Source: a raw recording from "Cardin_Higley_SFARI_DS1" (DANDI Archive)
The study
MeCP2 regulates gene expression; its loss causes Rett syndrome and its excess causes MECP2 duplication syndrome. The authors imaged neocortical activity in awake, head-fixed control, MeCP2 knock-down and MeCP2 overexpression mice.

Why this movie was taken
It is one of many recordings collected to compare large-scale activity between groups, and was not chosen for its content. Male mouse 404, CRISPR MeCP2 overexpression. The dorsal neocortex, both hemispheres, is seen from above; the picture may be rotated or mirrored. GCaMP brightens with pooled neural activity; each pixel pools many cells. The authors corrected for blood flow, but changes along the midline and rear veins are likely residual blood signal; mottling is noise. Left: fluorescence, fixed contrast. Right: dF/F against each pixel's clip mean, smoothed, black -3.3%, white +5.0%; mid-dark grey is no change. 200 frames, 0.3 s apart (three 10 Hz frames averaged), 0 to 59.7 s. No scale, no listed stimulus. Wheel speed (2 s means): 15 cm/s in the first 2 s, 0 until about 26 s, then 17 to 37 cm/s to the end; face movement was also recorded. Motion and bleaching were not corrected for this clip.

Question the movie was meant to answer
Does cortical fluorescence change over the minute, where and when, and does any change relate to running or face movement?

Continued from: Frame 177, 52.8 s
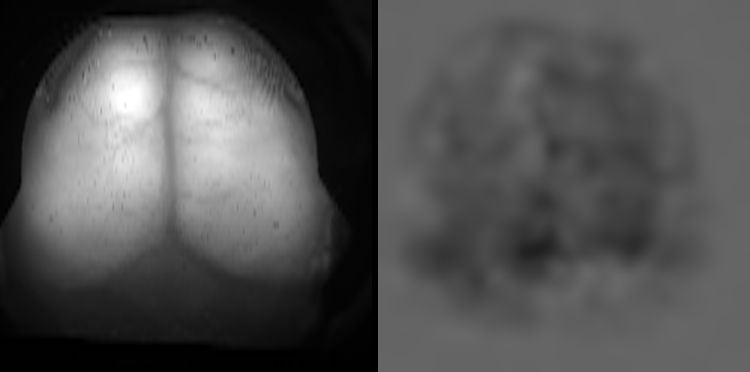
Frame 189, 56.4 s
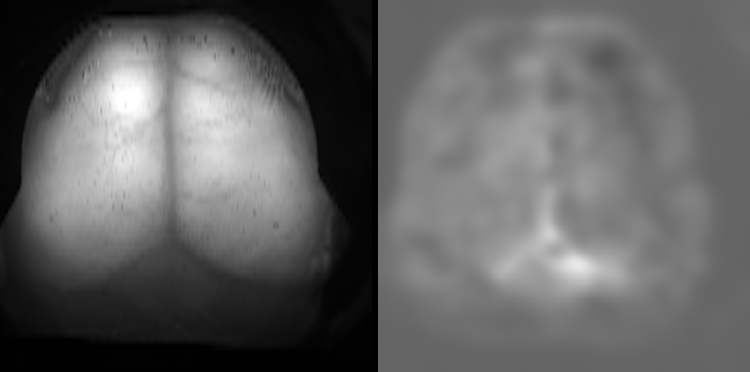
The cortex deepens its low, rebounds broadly, eases, and rises modestly once more during continued running. By 53.4 s nearly all of it is low, deepest in the lateral and posterior-lateral cortex of one hemisphere, probably somatosensory and visual. Frontal areas recover first by 54.0 s while that posterior-lateral region lags, so weaker local drive or inhibition may prolong its quiet. Both hemispheres then rise almost uniformly to about 1% above their mean at 54.6 to 54.9 s, fitting shared arousal drive. This peak comes nearly 3 s after the last, so the roughly 2 s rhythm I described was not steady.

After easing to about 0.3%, the cortex climbs again to a similar level by 56.4 s, this time most in central cortex, probably limb somatosensory, while frontal areas change less. That favours more local, movement-related drive in the second rise.

The midline and venous confluence go from dark at 55.2 s to strongly bright at 56.4 s, a far larger swing than in cortex. The bright signal traces the rear midline and both diverging veins, favouring changed venous blood volume or its imperfect correction more than I allowed earlier; brain movement remains possible. The rear brightness is therefore poor evidence of retrosplenial firing, and it may add to the central rise.

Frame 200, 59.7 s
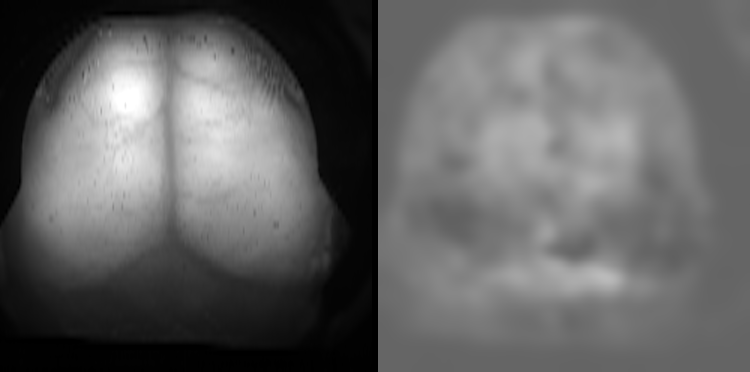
The cortex passes through another brief low, then activates frontal and finally medial-central areas as the mouse keeps running. At 57.0 s most areas are slightly low, deepest in one hemisphere's posterior-lateral cortex, while one frontal patch stays raised. By 57.6 s the other hemisphere's posterior cortex is raised, and by 58.2 s most cortex is near its mean. Paired frontal areas, probably motor, lift at 59.1 s. At 59.7 s they are still raised and paired medial-central patches, perhaps limb somatosensory cortex, join them at about 2% above their mean, while posterior-lateral cortex, probably visual, is only near its mean. This bilateral pattern suggests motor and limb-feedback drive rather than uniform arousal, although the central rise appears only in the last 0.3 s.

The core of the venous confluence flips from dark to bright between 58.2 and 58.5 s with little cortical change, so brain movement or a rapid venous pressure change is likelier than the slower blood-volume change I favoured at 56.4 s.

Over the minute, cortical activity fluctuates at rest and during running, with its strongest rise at running onset, and it averages higher while the mouse runs. Face movement is also greater during running (mean score 34, against 16 at rest), so the two are hard to separate here.

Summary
Neurons in both hemispheres share thalamic, neuromodulatory and callosal input, so their pooled firing, reported by GCaMP, often rises and falls together. At rest, this mouse's cortex fluctuated: widespread lows, hardest on medial-central cortex, near 4.5, 7.8 (the deepest, about 2.6% below the clip mean) and 13.8 s, a small frontal and lateral rise at 9.3 s and a broader, frontally weighted one at 11.7 s. A quieter stretch followed until about 25 s. Just before running began, paired posterior-lateral areas, probably somatosensory and visual, brightened at 25.5 to 25.8 s; the rise spread and peaked at 26.4 s, about 3.5% above the mean, then largely faded by 28.2 s as the wheel sped up. Activity then came in bouts, with broad rises near 31.8, 34.8, 45.0, 46.8, 48.9, 51.9, 54.9 and 56.4 s and lows at 36.3, 50.4 and 53.4 s. At the end, frontal and medial-central cortex were raised. Shared arousal and limb feedback probably drive much of this. Residual blood signal contaminates it: the rear veins are dark at rest and mostly bright in running, as expected if large veins hold less blood then. Brain movement may add to it.

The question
The movie answers this largely for running and partly for the face. Cortical fluorescence clearly changes over the minute, across both hemispheres and in regional patterns. It averages 0.8% below the clip mean at rest and 0.3% above it in running, even after the onset surge has passed; bleaching would push the other way. The clearest link is the rise at running onset, strongest in central and posterior-lateral cortex. It starts while the 2 s wheel mean is still zero, so it leads sustained running by a few tenths of a second, though whisking or a posture shift could come earlier. There is only one clear onset. Running does not fix the level: cortex is low at 36.3 s and raised at 48.9 s, and within running it does not follow wheel speed. Across 2 s windows, cortex rises with face movement over the whole minute (rank correlation 0.83), but face movement is also about twice as high in running. The link is weaker within rest (0.37, 12 windows) and within running after 28 s (0.53, 16 windows), so a separate role of the face is suggested, not shown. A control mouse and a knock-down mouse filmed in the same way also had brighter cortex in running than at rest, so nothing here is specific to MeCP2 overexpression, and one animal could not reveal its effect.

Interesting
First, rises differ in layout: frontally weighted at rest (9.3, 11.7 s), posterior-lateral at running onset (25.8 s). Different inputs, perhaps facial versus limb or arousal-related, may recruit different areas; the face score was highest for this rest period at 10 to 12 s. Confidence is moderate for the difference, low for the cause. Aligning many bouts to face video and unaveraged wheel speed would test it.

Second, broad bouts recur irregularly, about 1.5 to 3 s apart, from 45 to 57 s of running. This could be fluctuating arousal or posture. Confidence in a neural origin is low to moderate, because fast changes in the rear veins usually go the same way as those in cortex. Brightening of the margins and rear tissue is less telling, since light scattered from cortex could cause it. Pupil tracking, motion registration and a calcium-insensitive fluorophore would separate these.

Third, posterior-lateral cortex, probably visual, repeatedly departs from its neighbours: low at 40.2, 43.5 and, in one hemisphere, 54.0 s, relatively spared at 50.1 s. Local inhibition or changing visual drive could explain this, as could local vessel dilation; confidence is low. Atlas alignment, controlled lighting and electrode recordings would help.

